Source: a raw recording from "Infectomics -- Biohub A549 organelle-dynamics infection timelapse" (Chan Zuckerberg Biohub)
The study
Live A549 human lung adenocarcinoma cells carrying fluorescent reporters were imaged over time on the Mantis label-free and light-sheet microscope under three conditions: uninfected, dengue virus (MOI 5) and Zika virus (MOI 5), with 81 fields per condition for this marker.

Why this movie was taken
It is one of many fields collected to follow cell and organelle dynamics during infection, and was not chosen for what it shows. This field is from the Zika well, B4. Left: fluorescence, green = CAAX-mScarlet (plasma membrane), magenta = H2B-IFP (nucleus). Right: label-free phase of the same field, one plane. No channel reports which cells are infected. There are 11 frames, 120 min apart, from 5 h to 25 h after infection (taking the archive's 'hours post perturbation' as the first frame); 0.260 µm per pixel. Fluorescence is a projection that may not span the cells' whole depth, reduced in size, shown with gamma 0.7 and fixed contrast; the brightest parts can saturate. Bleaching, drift and focus are uncorrected. Fields of one well can overlap, so they are not independent replicates.

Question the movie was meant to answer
How, if at all, do the number, shape, position, membrane and nuclei of the cells change between 5 and 25 h after Zika virus was added?

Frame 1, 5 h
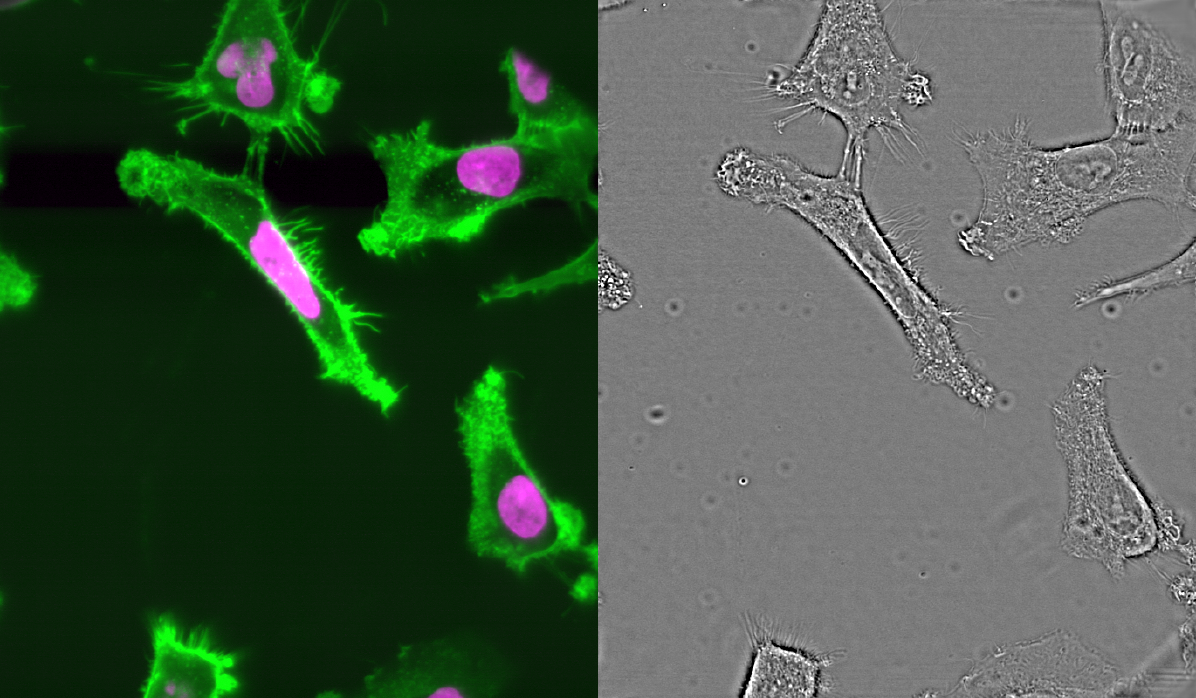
A549 cells are adherent, motile lung epithelial tumour cells, sparse enough here to crawl largely as individuals. Prenylated CAAX-mScarlet sits in the inner leaflet of the plasma membrane and reports folds, protrusions and some internalised membrane; H2B-IFP marks chromatin. Zika virus enters by endocytosis and replicates on remodelled ER beside the nucleus, so neither reporter sees the virus. The experiment asks whether infection eventually alters cell shape, adhesion, division or survival.

At 5 h the cells look alive, spread and in interphase. The long central cell is stretched between two membrane-rich ends, probably competing protrusions, and its nucleus is elongated along the same axis, as expected when cell tension shapes it. Fine filopodia or retraction fibres line its flank, and thin strands join it to the cell above, either as contacts or as remnants of a recent separation. Dim mScarlet puncta inside the cells are probably endosomes. Most nuclei are smooth, with darker gaps that fit nucleoli, but the upper cell's nucleus is lobed, perhaps from an earlier faulty division, since such shapes also occur in uninfected tumour cells. No cell is clearly rounded, mitotic or fragmenting. This fits the early phase of a flavivirus cycle, but equally fits uninfected cells.

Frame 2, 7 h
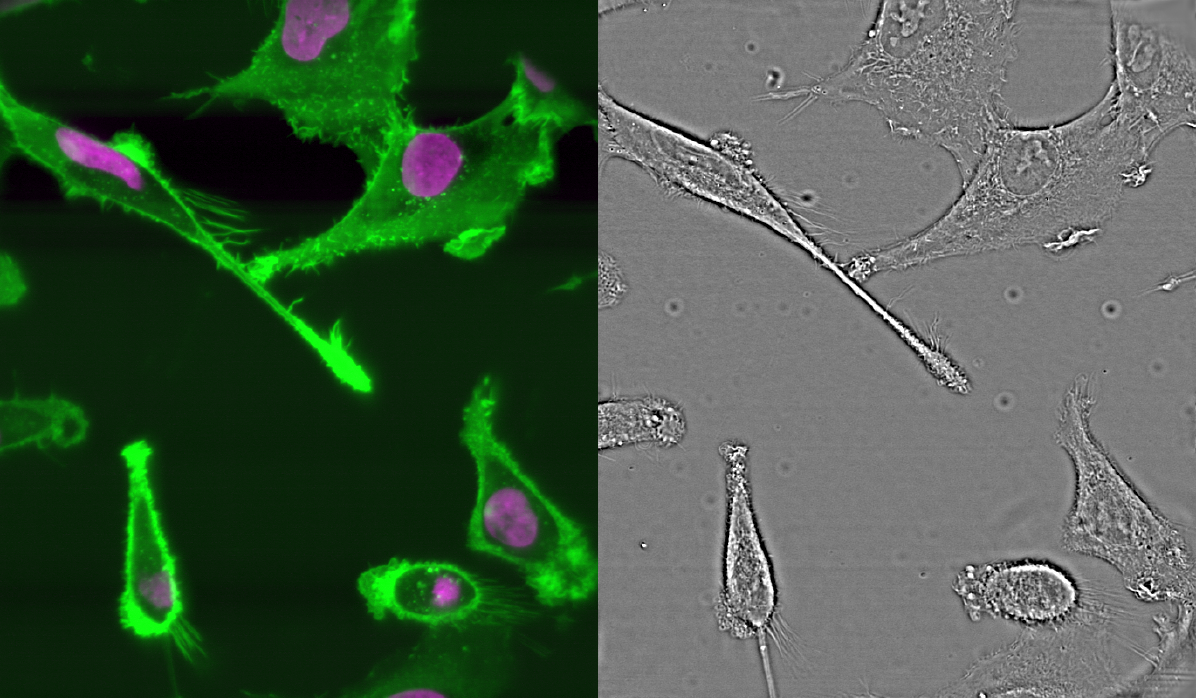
The long central cell has resolved its two-ended tug-of-war: its upper end has become the front and the other a trailing tail. Its nucleus has moved about two nuclear lengths forward while the tail tip has barely moved, so rear adhesions are probably holding while the body advances. The tail has thinned, with mScarlet concentrated at its tip, probably because surplus membrane folds there. Fine fibres beside the narrowing part fit retraction fibres. The strands to the upper cell are gone, so that contact was transient.

The upper cell has spread and now meets its right-hand neighbour, which has extended an arm to the central cell's tail.

Below, a tapered cell trailing a thin fibre has probably crawled in from the lower edge. A compact oval cell with a small, bright H2B mass has also appeared; it may be rounding up, migrating or starting to die, but its chromatin is not clearly fragmented. Motility remains vigorous, and nothing here is specific to Zika.

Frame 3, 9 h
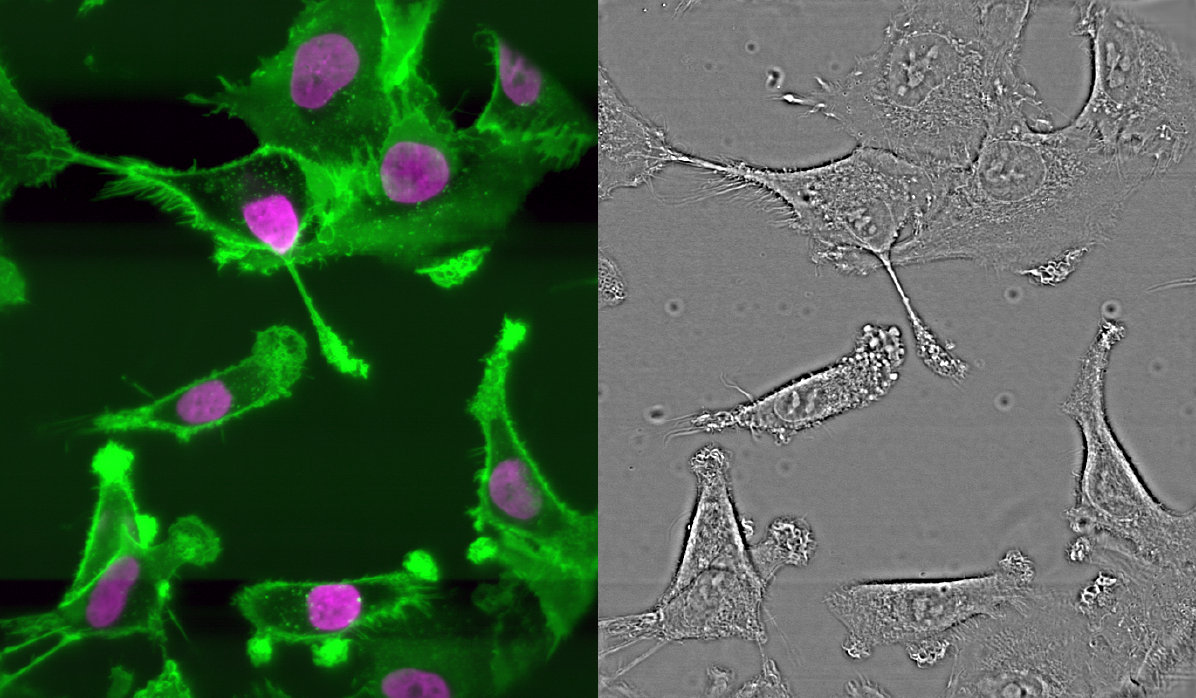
The long central cell has probably reversed direction, so the front and tail I assigned at 7 h were not fixed. Its nucleus has moved back toward the nearly stationary tail tip, while its former front has narrowed to a fringed strand that reaches a cell at the left edge. The nucleus is now compact, with brighter H2B and a point at the base of the tail, which fits a thicker nucleus under local tension; it shows no fragmentation. The cell now abuts its two upper neighbours, and folded or overlapping membrane probably concentrates mScarlet at the contact.

The compact oval cell has probably shifted sideways and re-spread, with a larger, intact nucleus, which weakens the suggestion that it was dying. Another cell has probably crawled in from the left edge behind a broad, ruffled front. The tapered lower-left cell has either spread several protrusions or been overlapped by a neighbour. Adhesion and motility therefore remain active, with no recognisable effect of Zika yet.

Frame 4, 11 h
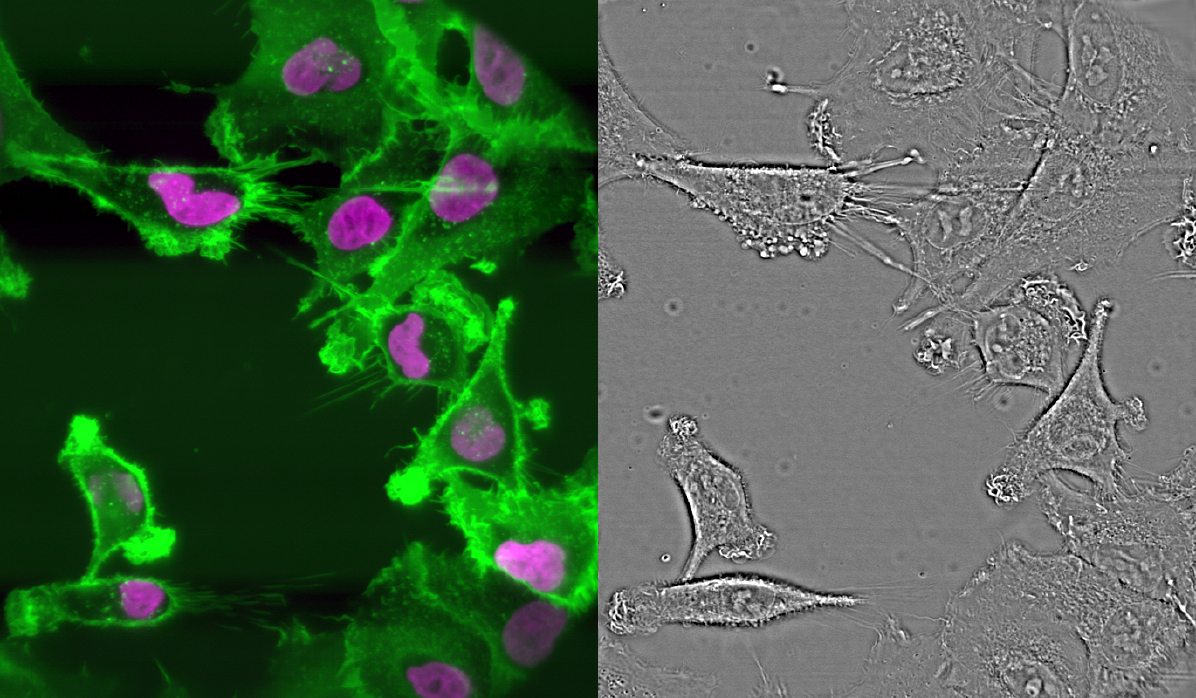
Cells are still detaching, crawling and regrouping vigorously. The long central cell has probably released its tail adhesions and pulled away from the upper group: the tail is gone, and membrane-rich fibres now bridge the gap. The cell that entered from the left edge at 9 h has probably crawled about 50 µm toward its former ruffled front to join the group, with long retraction fibres trailing behind it. The re-spread oval cell at the bottom has likewise probably moved a similar distance left behind a new ruffle, leaving fibres along its path. With 2 h between frames, these identities are inferred.

Two cells now have sharply bent nuclei. In the cell newly beside the group, mScarlet puncta gather in the nuclear hollow, probably endosomes around the centrosome and Golgi. In other cells Zika replication compartments move toward the nucleus and merge beside it [PMC10754076], so one might press on it, but squeezing during migration could do the same, and the upper cell's nucleus was already lobed at 5 h.

More nuclei are in view, at least partly through arrivals from the edges. A division between frames could explain an extra nucleus in the upper group, but no mitosis is visible, nor any fragmented chromatin.

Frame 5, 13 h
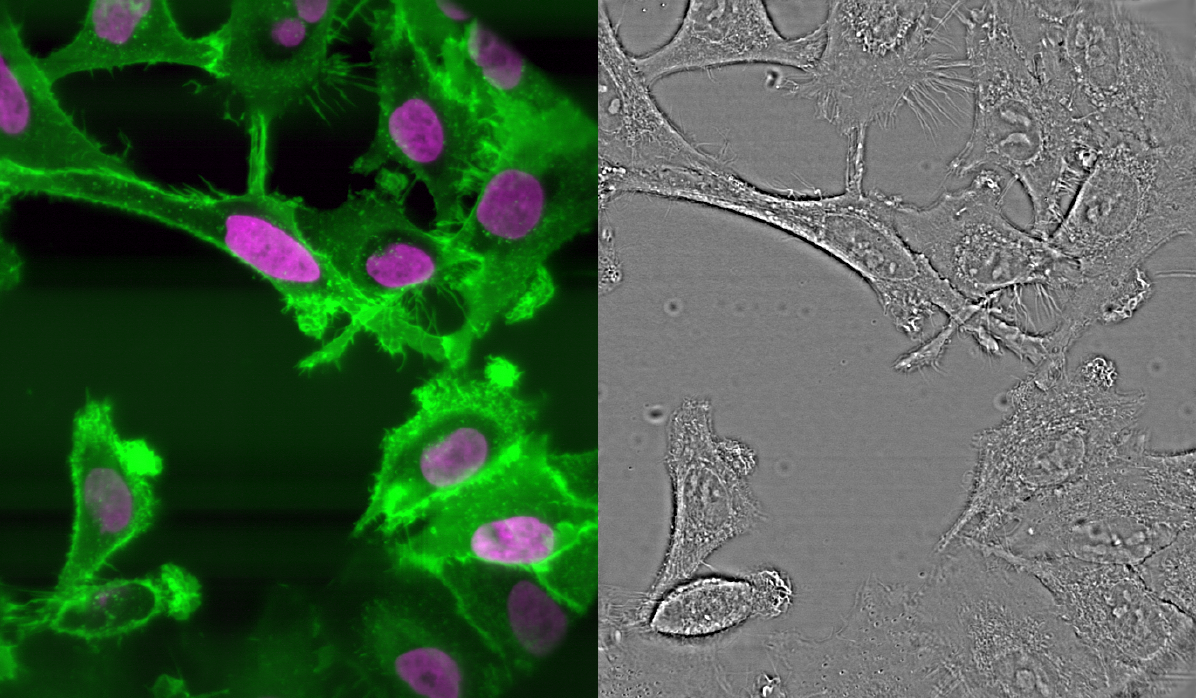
The bent nuclei from 11 h now look like reversible deformations. The long central cell has probably crawled back to the upper group, trailing a long tail to the left edge, and its nucleus is a smooth ellipse along the cell's axis. Stretching tension has probably straightened it, which weakens the idea of a lasting viral indentation. The other bent nucleus is probably the one now beside it, with puncta still gathered at a shallow notch, though these neighbours could have swapped places.

The lobed-nucleus cell has withdrawn upward, leaving radiating retraction fibres and a tether to the central cell; its nucleus now appears as two separate lobes. More cells have entered from the upper left.

The bottom-left cell has shortened into a thick oval and formed a ruffled or blebbing protrusion at its right end. Its H2B signal is almost gone. The nucleus may lie outside the dim projection here, so early death, though possible, is unproven.

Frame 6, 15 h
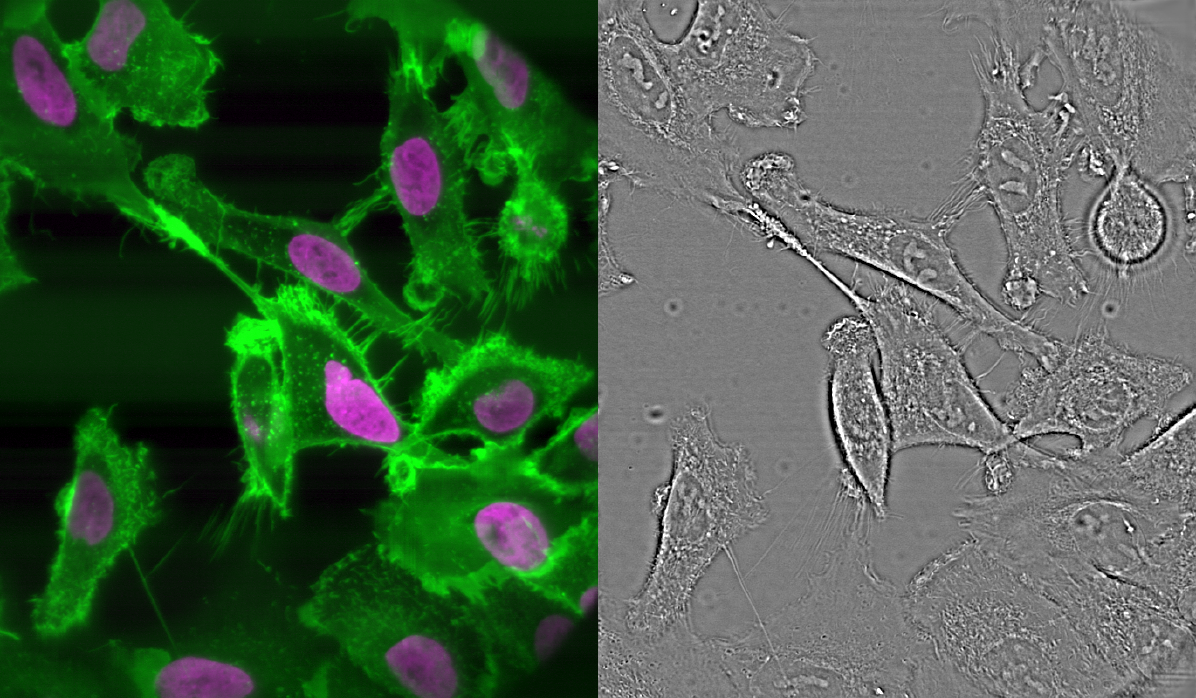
Contacts are breaking and re-forming again. The long central cell, recognised by its bright H2B, has probably crawled away from the upper group toward the lower-right cells. A taut, membrane-rich strand still links its rear to the cell at upper left, and fine fibres bridge to its former neighbour, which has stretched out. Its nucleus now has a rear lobe, so bending has returned, probably with migration forces.

The thick oval cell with almost no H2B signal has probably crawled up beside it, led by a ruffled cap and trailing retraction fibres. That migration weakens my suggestion of early death; low reporter expression or a nucleus outside the projection better explains the dim H2B.

At upper right, a cell, probably the one spread there at 13 h, has rounded into a smooth, refractile ball held by radiating retraction fibres. Its H2B has shrunk from a broad nucleus to two small, adjacent clumps. Smooth rounding, retained fibres and compact chromatin make mitosis the likeliest reading, with most of the chromosomes probably above the projected depth; no complete plate is visible, so detachment or early death is not excluded. The cell with the two-lobed nucleus has probably left through the top edge.

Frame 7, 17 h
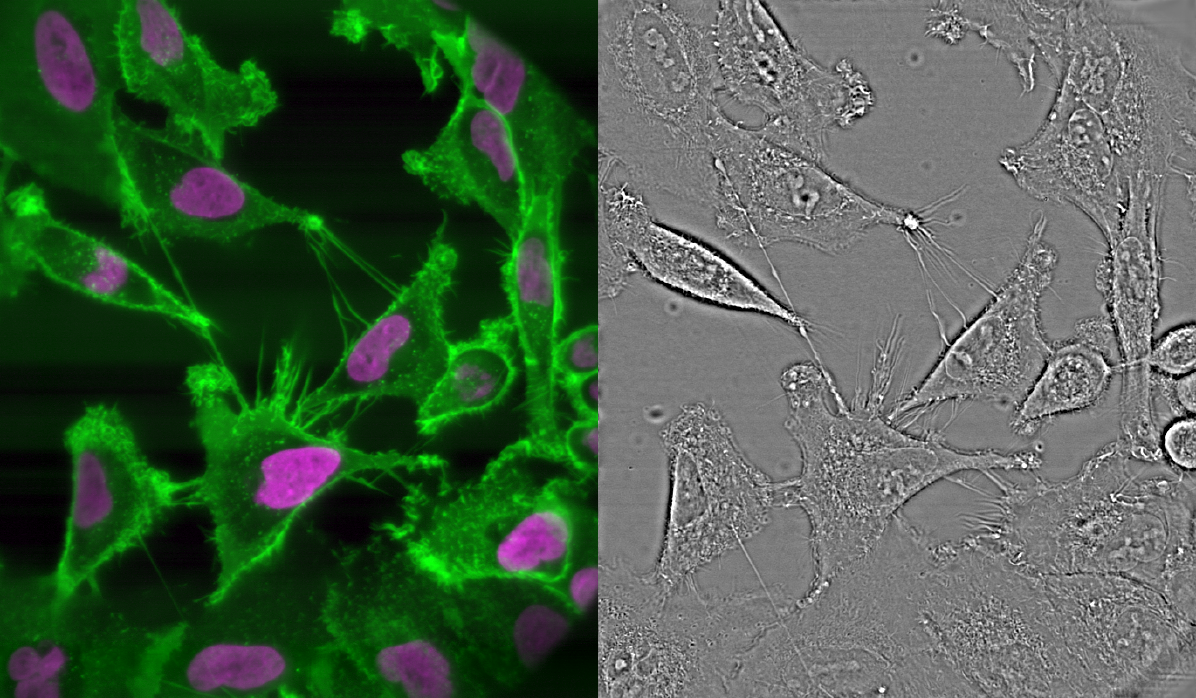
The cells are dispersing again, pulling old contacts out into fibres. The bright-H2B central cell has backed away from its right-hand neighbours and spread several arms: one ruffled, one drawn toward the right, and one meeting the cell at lower left. Competing protrusions probably leave it without a single front. The rear lobe of its nucleus has largely smoothed into a notch, further evidence that these shapes can be reversible.

Its former upper neighbour has probably withdrawn up and left, gathering into a membrane-rich tip whose branching fibres still reach a cell with a bent nucleus. The thick, dim-H2B cell has probably crawled away as the spindle at left, further weakening early death.

The cell that rounded at 15 h may have divided. At right, a compact cell with a small, faint nucleus is joined by a thin thread, passing an elongated cell, to one of several round cells at the edge. Daughters still linked by an intercellular bridge would look like this, but so would a retraction fibre between unrelated cells, and the ball may simply have re-spread. Separation of chromosomes was not captured. Nothing clearly indicates Zika-induced death.

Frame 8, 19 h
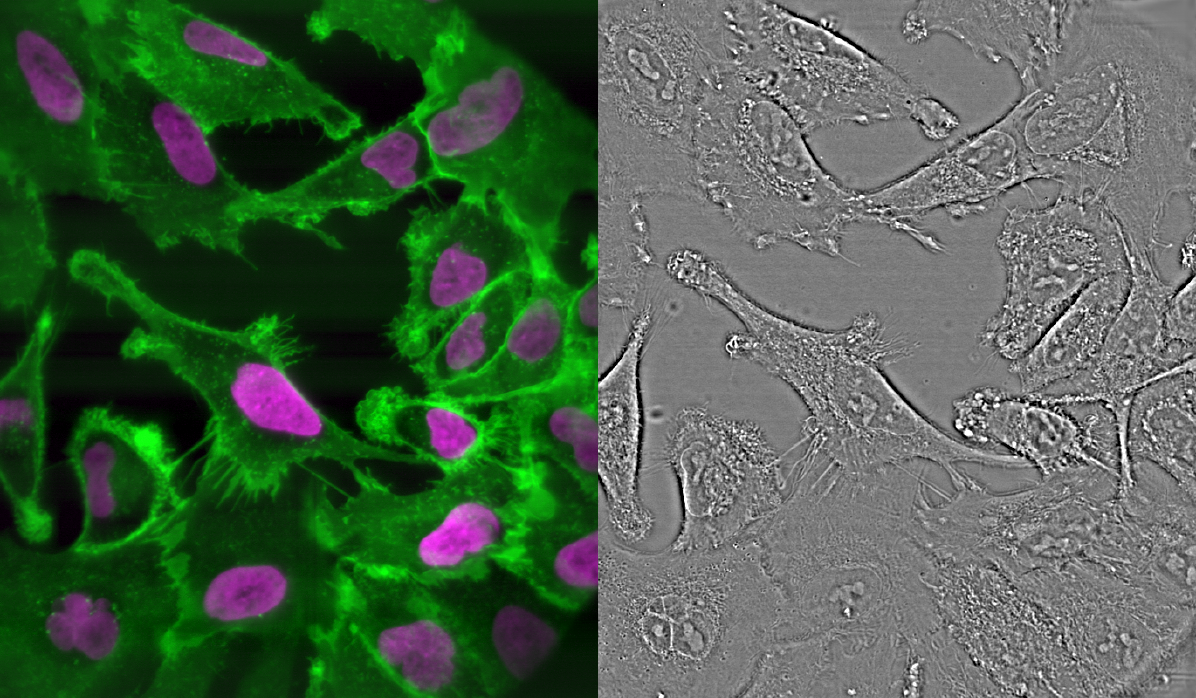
The cells are reconnecting and filling the gaps, with no sign of lost adhesion. The bright-H2B central cell has crawled up and left, extending a long arm with a membrane-rich tip while a thin tail still reaches the right-hand group. Its notched nucleus is now smooth and lies along this new axis, again fitting reversible, tension-driven shaping. Fine fibres fringe its lower margin, where a broad, flat cell has advanced from below.

The old fibres between the upper-left and right-hand cells are gone, and another cell probably stretched in from the right to make a new bridge.

The round cells at the right edge have gone, and spread or compact cells with intact nuclei occupy that region. They have probably re-spread, perhaps after division, which argues against death, although some may have left the field. One compact newcomer carries a ruffled or blebbing cap.

At lower left, a many-lobed nucleus has come fully into view. Failed division, folding or a viral effect could explain it, and nothing separates these.

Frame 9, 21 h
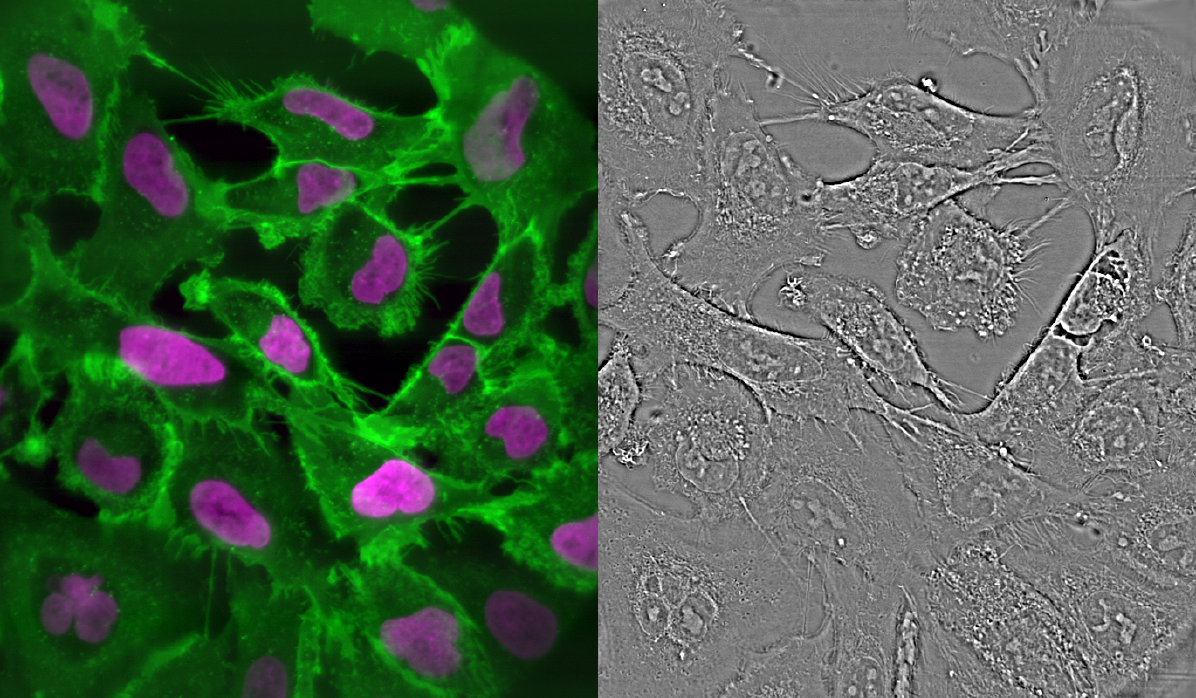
The cells are closing the gaps by crawling past one another and thinning their old contacts into fibres. The bright-H2B central cell has followed its long arm left by about a nuclear length, so that arm became the front. It has widened against its left-hand neighbours, and its nucleus has stretched along the new axis. The compact cell behind it has probably followed its own ruffled cap into the vacated gap, trailing retraction fibres.

Above, a rounded-up-looking but flat cell has probably detached from the right-hand cluster: ruffles face the gap and fibres mark its former side. Its nucleus is now bean-shaped, as is the lower-left neighbour's, beside a granular hollow in phase. Organelles around the centrosome or a Zika replication compartment could both sit there.

The many-lobed nucleus remains deeply lobed, so it fits a stable abnormality better than transient squeezing. Chromatin is unfragmented and no mitosis is visible; motility persists at 21 h without clear cytopathic change.

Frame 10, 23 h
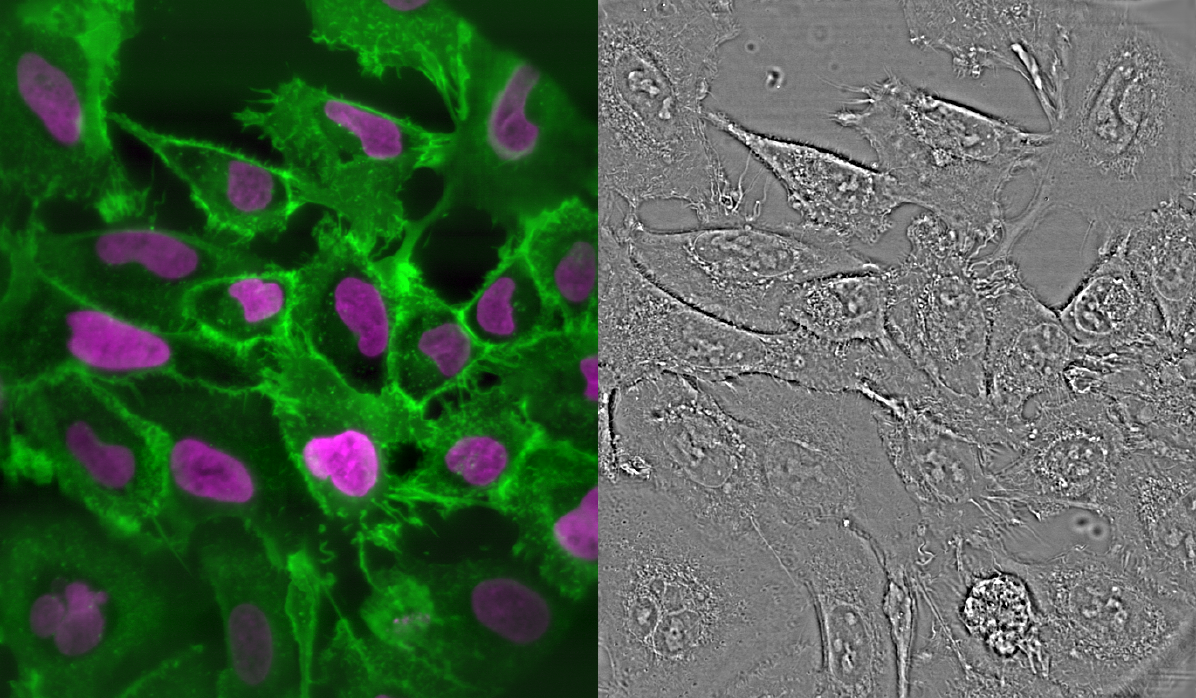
A cell at the bottom has rounded up, and is either dividing or dying. At 21 h it was spread, with granular cytoplasm and a mottled nucleus; now it is a small, refractile, grape-like ball with fine fibres around it. Its broad nucleus has gone, leaving a short, compact, granular bar of H2B about 9 µm long. Condensed chromosomes seen partly outside the projection would look like this, and uninfected cells in this experiment can become equally blebbed, with only small H2B patches, and then re-form two nuclei. Apoptosis with blebbing and chromatin breakdown would also fit, so the frame alone does not decide. In other work Zika left wild-type A549 cultures largely intact for 6 days at low dose, with clear apoptosis only when the RNA sensor RIG-I was missing [PMC7349056], so virus-driven killing is not the default expectation.

Its neighbours remain adherent and motile. The flat, ruffled cell has advanced into the central gap and joined cells on both sides, its bean-shaped nucleus lengthening. The bright-H2B cell continues left, and the cell above has probably crawled left too, led by or still anchored through a long, thin process. The many-lobed nucleus and the lower-left bent nucleus persist, so not every deformation is quickly reversible.

